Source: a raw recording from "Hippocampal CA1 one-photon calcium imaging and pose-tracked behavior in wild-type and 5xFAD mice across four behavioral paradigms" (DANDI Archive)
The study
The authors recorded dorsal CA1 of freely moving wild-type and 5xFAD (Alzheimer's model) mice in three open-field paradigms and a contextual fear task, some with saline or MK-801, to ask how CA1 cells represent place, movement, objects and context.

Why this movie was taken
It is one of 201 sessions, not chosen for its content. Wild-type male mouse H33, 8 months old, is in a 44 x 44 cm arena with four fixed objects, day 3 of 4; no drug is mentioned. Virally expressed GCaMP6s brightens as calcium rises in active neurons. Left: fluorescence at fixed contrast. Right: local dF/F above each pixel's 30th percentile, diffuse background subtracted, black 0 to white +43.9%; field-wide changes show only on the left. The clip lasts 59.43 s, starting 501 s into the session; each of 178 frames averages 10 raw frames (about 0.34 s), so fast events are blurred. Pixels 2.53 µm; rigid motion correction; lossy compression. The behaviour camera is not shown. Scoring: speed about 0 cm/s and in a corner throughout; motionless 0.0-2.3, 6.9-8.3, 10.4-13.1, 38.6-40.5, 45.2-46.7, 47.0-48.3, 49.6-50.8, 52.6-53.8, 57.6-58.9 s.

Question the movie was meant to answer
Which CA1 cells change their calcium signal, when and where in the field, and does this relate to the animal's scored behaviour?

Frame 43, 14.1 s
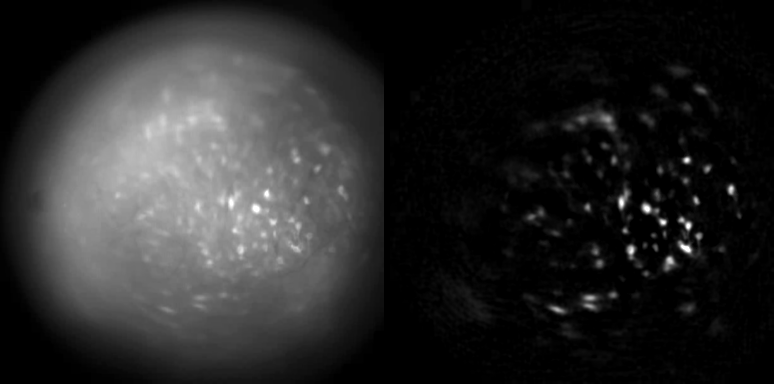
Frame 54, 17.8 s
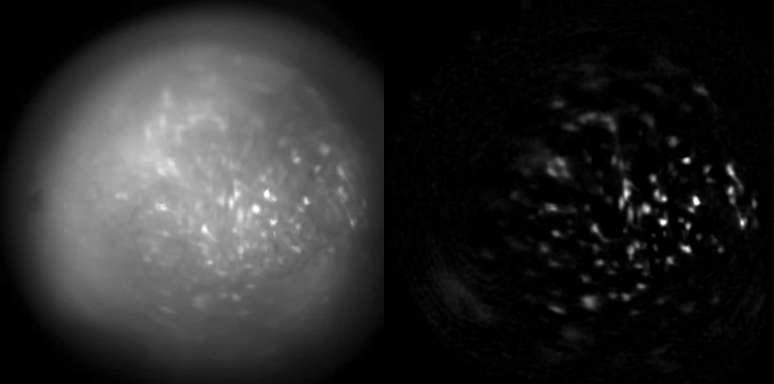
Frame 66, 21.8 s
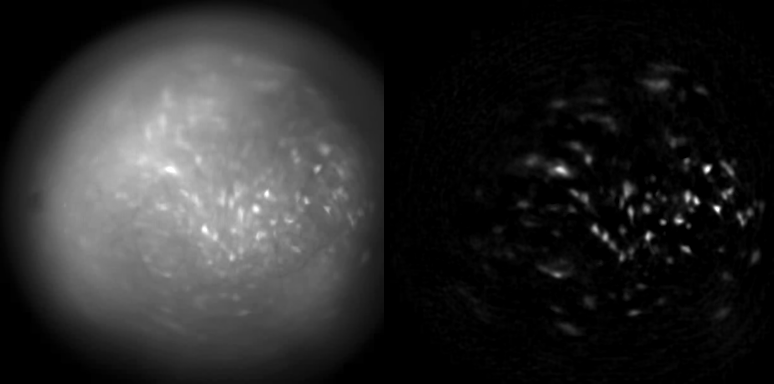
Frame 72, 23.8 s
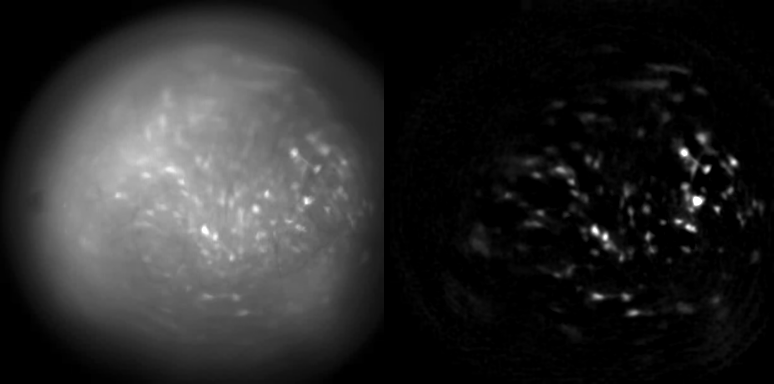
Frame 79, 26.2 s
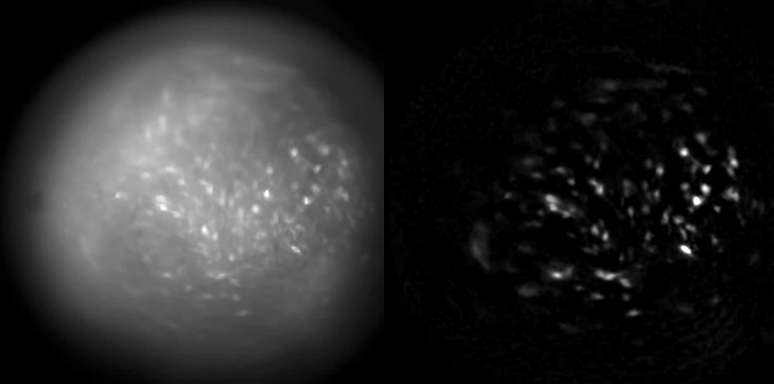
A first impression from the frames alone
Near-silent spells in new recruitment fall late in stillness or at its end. During these spells the cells already bright mostly dim and few new ones rise; scattered recruitment then resumes within about a second. The spells depart from what independently timed cells would give. Low arousal, a shared inhibitory state, or gaps between ripple clusters could produce them, but none was recorded. The timing is opposite to a simple expectation that stillness raises population bursts.

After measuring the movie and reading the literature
One shared recruitment lull, not tied to stillness
In one minute of a resting mouse's hippocampus, cells tend to light up in clumps, but only one of the four reported lulls (at 40 s) is deeper than chance once all moments are searched, and the lulls are not shown to follow stillness; the diffuse background glow does, fading in seven of nine still bouts and recovering as they end.

The decisive tests (full-rate traces over all still bouts of the session, head acceleration, pupil, field potential) cannot be run on this clip. What can be checked is whether four reported lulls exist, and whether they fall late in stillness.

The mouse sits in a corner for the minute. Across 183 cell-like spots, onsets of brightening do clump. Variance is about 1.5 times that of independently shifted cells and stays at 1.4-1.5 after regressing codec noise and residual shift, thinning spots to 14 px, or shifting neighbours together. Planted silence is detected.

But only 1 of the 4 spells, at 40 s, is deeper than chance once every window is searched (p=0.037). The 46 s spell passes only a local test (p=0.014, search-wide 0.84), and those at 12.8 and 53.7 s pass neither. A similarly deep, also non-significant lull at 24.5 s lies outside scored stillness. Low windows as a group are not above chance (7 against 3.7, p=0.11). Bright cells dimming is ordinary: 82% fall in a typical frame.

The link to stillness is not supported. The late-bout deficit ranges from p=0.03 to 0.26 for onsets; leaving out the one bout around 40 s leaves 3.92 against 4.14 onsets per frame. Right-panel spots lean further towards it (p=0.017 for rise), and that is the best evidence in its favour. Onsets in stillness overall equal the rest.

In other movies, spaced spots show deep lulls in 1 of 4, a codec-confounded movie; clumping repeats in 3 of 4, counting that movie.

Could the making of the clip produce it? A 1.97 s rhythm in cell-free tissue is a compression signature, but the lulls do not follow it. Averaging to 0.34 s hides ripples and brief bursts, and one minute out of ten gives only nine bouts. Neither averaging nor one-photon overlap explains the clumping after the controls above.

What follows stillness is the diffuse glow. In cell-free areas it falls in 7 of 9 bouts and rebounds after 8 of 8 measurable ones, beyond random bout placement, and survives shift regression; in other movies it falls in 2 of 3 bouts and tracks speed in 4 of 4. This was a post-hoc test. Its cause is untested: neuropil calcium, blood flow or focus. The summed cell signal does not follow it.

The nearest opened paper shows that CA1 firing changes with small movements in immobile head-fixed mice (PMC13400744). The record mentions no such lulls, and the source paper was not found. Left as new is a single lull in one mouse.

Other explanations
1. Lulls coupled to small movement or arousal: about 25%. For: late-bout direction; glow tracks stillness here and speed in 4 of 4 other movies. Against: weak p values, one bout carries the effect, cell signal does not follow the glow.

2. Gaps between ripple clusters or a shared inhibitory state: about 5%, untestable here. No field potential was recorded, and 0.34 s frames with GCaMP6s cannot resolve ripples.

3. Codec, averaging or display artefact: about 5%. For: a 1.97 s codec rhythm in raw movies. Against: clumping and low windows survive its regression and phase-keeping shifts; the left panel was used.

4. Motion, focus or shared out-of-focus light: about 5%. Against: shift at most 0.14 px, step correlation -0.02 with onsets, thinning and tile shifts keep the effect. Shift steps do correlate 0.23 with glow change, and focus or blood-flow change could still cause the glow.

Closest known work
PMC13400744 (Sartorato et al., Nat Commun 2026; passages opened), the nearest opened. Same: CA1 in immobile mice changes with small movements; going from quiet to whisker-active immobility raises in-field place cell firing about 1.7-fold, not out-of-field firing, and ripples fall about 70%. Differs: head-fixed electrophysiology with pupil and whisker video; the passages read report no recruitment pauses late in bouts. Left as new: one joint lull in one freely moving mouse, with no tested cause, and a post-hoc link of glow to still bouts.

Not opened, search openings only: PMC9275824 (ripples only in UP states); PMC8917132 (hyperpolarisation before ripples); PMC12517686 (25 ms CA1 ensembles); PMC6338468 (striatal neuropil glow reflects collective spiking).

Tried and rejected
Raw spot traces without surround subtraction: dominated by a field-wide jump near 7 s (58 onsets in one frame), not used. Right panel: somewhat stronger late deficit (onsets p=0.04, rise p=0.017) but it is background-subtracted per frame. Codec rhythm and lateral motion as cause of the lulls: rejected. More recruitment after stillness: left-panel spots p about 0.1-0.7 depending on measure, right panel about 0.02-0.06. Onset clumping in rec_16239982: not used, codec-confounded. The 19.8 fps movie shows no 59-frame rhythm, possibly aliased by 7-frame averaging. Withdrawn from my first draft: that the 46 s spell stands beyond chance, that clumping repeats cleanly in every movie, and that the lulls are probably tied to arousal.

